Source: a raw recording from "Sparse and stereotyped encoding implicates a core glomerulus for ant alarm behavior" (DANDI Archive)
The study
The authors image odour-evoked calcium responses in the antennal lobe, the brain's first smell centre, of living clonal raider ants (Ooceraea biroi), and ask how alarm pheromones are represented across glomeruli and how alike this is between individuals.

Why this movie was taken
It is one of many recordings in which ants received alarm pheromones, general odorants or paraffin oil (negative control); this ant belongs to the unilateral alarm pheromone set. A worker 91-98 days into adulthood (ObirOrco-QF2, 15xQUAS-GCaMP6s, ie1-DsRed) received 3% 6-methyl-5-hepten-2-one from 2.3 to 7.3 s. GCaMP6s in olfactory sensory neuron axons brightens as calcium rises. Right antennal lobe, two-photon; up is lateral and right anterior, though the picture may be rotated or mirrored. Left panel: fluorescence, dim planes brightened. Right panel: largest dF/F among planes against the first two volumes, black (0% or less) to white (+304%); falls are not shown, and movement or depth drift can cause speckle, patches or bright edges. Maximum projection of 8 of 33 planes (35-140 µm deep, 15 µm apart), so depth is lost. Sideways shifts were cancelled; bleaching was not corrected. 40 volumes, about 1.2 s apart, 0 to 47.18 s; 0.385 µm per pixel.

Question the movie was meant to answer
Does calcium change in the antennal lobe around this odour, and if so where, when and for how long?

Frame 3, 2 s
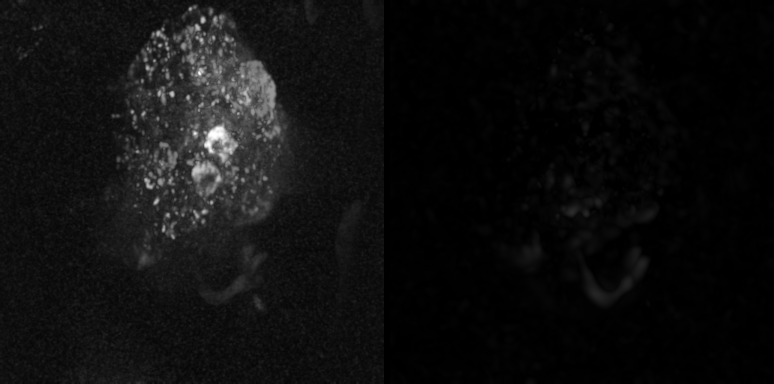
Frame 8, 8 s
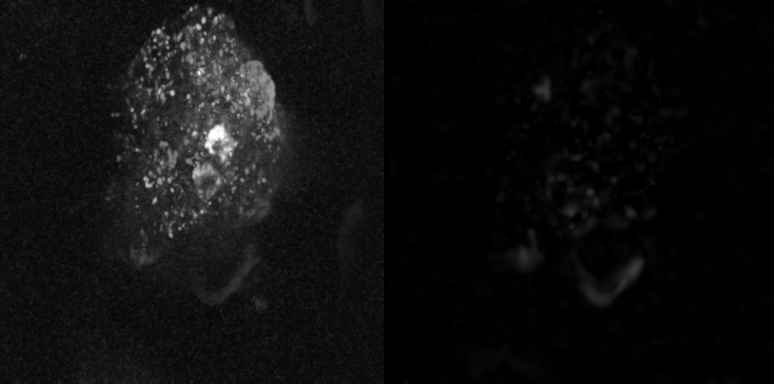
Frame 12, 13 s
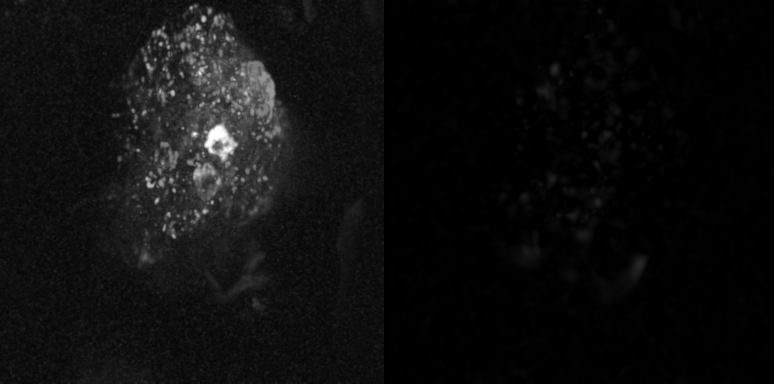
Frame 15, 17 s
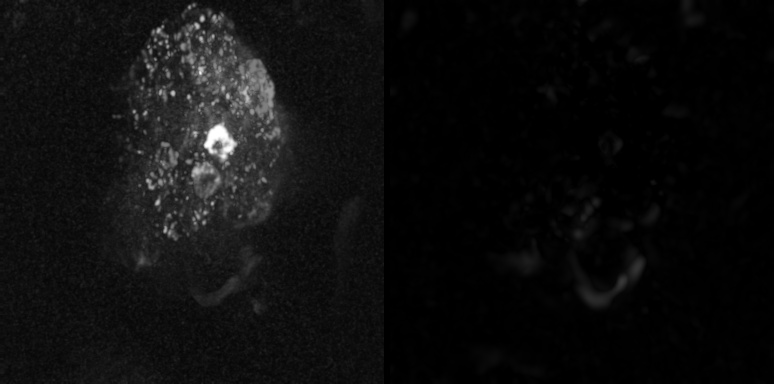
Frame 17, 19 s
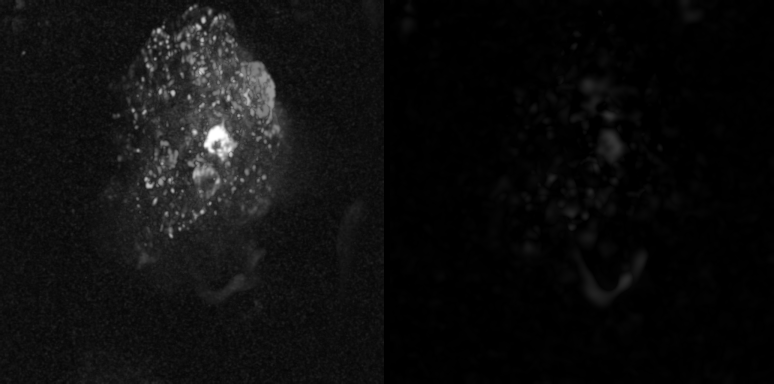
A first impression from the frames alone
A single compact patch of sensory axon terminals follows the odour. Seen: the patch appears between the 4 and 5 s volumes during the odour. It keeps the same place and wedge shape while its dF/F climbs to about 40% at 8 s, then fades to about half by 13 s and about 9% by 17 s. Its smooth course does not copy the changes of the medial strand. Known: receptor neurons sharing a receptor usually converge on one glomerulus, and sparse input was reported for two other alarm odorants in this species. Inference: one receptor type, or a subregion of its glomerulus, probably carries the detectable input for this odour. Earlier notes say a repeat trial showed it too, and that 4-methyl-3-heptanol drove it more weakly and about a second later, so it may be a shared alarm input.

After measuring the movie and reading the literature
One small odour-following spot in an ant's brain
When one ant smelled an alarm odour, one small spot of smell-nerve endings in its first smell centre brightened for about ten seconds, and the same spot brightened in all three recordings viewed from this ant (two with this odour, one with another alarm odour), although a control without odour could not be checked.

Two tests the claim needs could not be run: a paraffin oil trial was not among the movies, and the planes are merged, so a shift in depth cannot be excluded directly. What follows is limited to three recordings of one ant.

In the antennal lobe, sensory neurons sharing a receptor usually gather in one glomerulus (established knowledge), so an odour detected by few receptors should light few spots. In this ant, given 3% 6-methyl-5-hepten-2-one, one wedge about 8 um across brightens between the 3.6 and 4.8 s volumes, peaks at 38% just after the odour ends, falls to 43% of that peak by 13 s and is near 7% at 17 s. The fluorescence panel, which is not a ratio, brightens by up to 30% relative to a surrounding ring, while the tissue moves sideways by at most 0.7 px. The medial strand follows a different course.

A search using only the odour's timing found this place in 3 of 3 recordings of the ant: two of this odour and one of 4-methyl-3-heptanol. It was the only region found in the two ketone trials and one of five with heptanol. The same search at later times found nothing there.

Other results weaken the reading. The repeat is weaker, with bumps up to 17% outside the odour and a ring that also rises. Two of two other ants given the ketone do not clearly show the spot: one has nothing near the expected place, the other has an odour-shaped spot inside a lobe-wide rise. Their lobes align poorly, so this is neither a match nor a true absence.

The reader's interpretation is partly supported. A local sensory input is the best reading; one receptor type or one glomerulus is inference. "The" input is too strong, because 8 of 33 planes are shown and long responses escape the search. Both odours drive the spot, but a weaker and later heptanol response is not established, because the two ketone trials differ from each other by as much. The air switch remains a rival for the patch, although a second, ventral spot that answers heptanol and not the ketone shows that odour-specific signals are present.

The source paper could not be opened; its title reports sparse alarm coding. The nearest paper read, PMC11265976, describes six alarm glomeruli for two other odorants, and this patch might be one of them. It is best seen as another example of a known kind of response.

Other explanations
1. Depth shift or motion artefact (about 15%). For: strand, ventral cluster and the repeat movie fluctuate; depth is not visible. Against: flat ring in the main movie, fixed place, odour-timed in 3 of 3, nothing at shifted times.
2. Air or valve switch rather than odour (about 15%). For: both odours in this ant drive it, with no blank movie. Against: the group's later study describes redirecting part of a steady air stream and checking for a steady baseline with paraffin oil in each ant (PMC11265976), but that is a different experiment. In this ant heptanol also lights a ventral spot at (163,208), 23-35%, that stays at or below 9% in frames 3-11 of both ketone trials, so odours are reaching the ant; this does not clear the patch itself.
3. An axon bundle or part of a glomerulus rather than a whole one. For: fine streaks in the fluorescence panel. Cannot be settled here.
4. 'The' detectable input: only 8 of 33 planes are shown, and the timing template misses the large, long responses of rec_16003419, so long or unsampled responses could be missed. Not established.
5. Heptanol weaker and later: peaks 20% against 38 and 27%, half-rise 5.6 s against 4.9 and 4.2 s. The two ketone trials differ by as much, so not established.

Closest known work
PMC11265976 (opened) is the nearest paper read: same species, line and lab. Same: sparse alarm-odour responses in few reproducible glomeruli (PGb, PGa, G1-G4), including to 4-methyl-3-heptanol. Different: it images 4-methyl-3-heptanone and 4-methyl-3-heptanol, with focal glomeruli shown at 48%, not 6-methyl-5-hepten-2-one at 3%. Left as possibly new: only the place and brief course of a 3% 6-methyl-5-hepten-2-one response in one ant; I cannot rule out that it is one of the six named glomeruli.
PMC10334690 (tried, not open): the source paper.
PMC9941220 (opened): the species' alarm pheromone; no match for this odour's name.
PMC13733831 (opened, abstract only): spontaneous activity in pupae with the same sensor.
PMC2841603 (not opened; listed): odour calcium imaging in a carpenter ant.

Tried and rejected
Matching across ants: registration to the main lobe gives only r=0.65-0.66, so positions are rough. Around the expected place, rec_16003485 gives no course better than r=0.46. rec_16000746 gives r=0.89 with 18-22% near (150,110), but much of that lobe rises from frame 3, so it is a lead only. In rec_16003419 (4-methyl-3-hexanol) a 370 px spot at (145,114) passes the timing template at r>0.75 but not 0.85; its course is jagged, near 10% until frame 7 and 54% at frame 8. I dismissed it earlier and now keep it as a lead. rec_16003485, whose lobe overlays rec_16003419 at r=0.95 and may be the same ant, shows 1-10% there in frames 3-12 with the ketone, which speaks against a shared input in that ant.
False-positive check: at shifted times, r>0.85, 1 of 12 searches over six movies gave a region, in rec_16003419 at (215,160). Plane-by-plane registration is impossible from the projection.

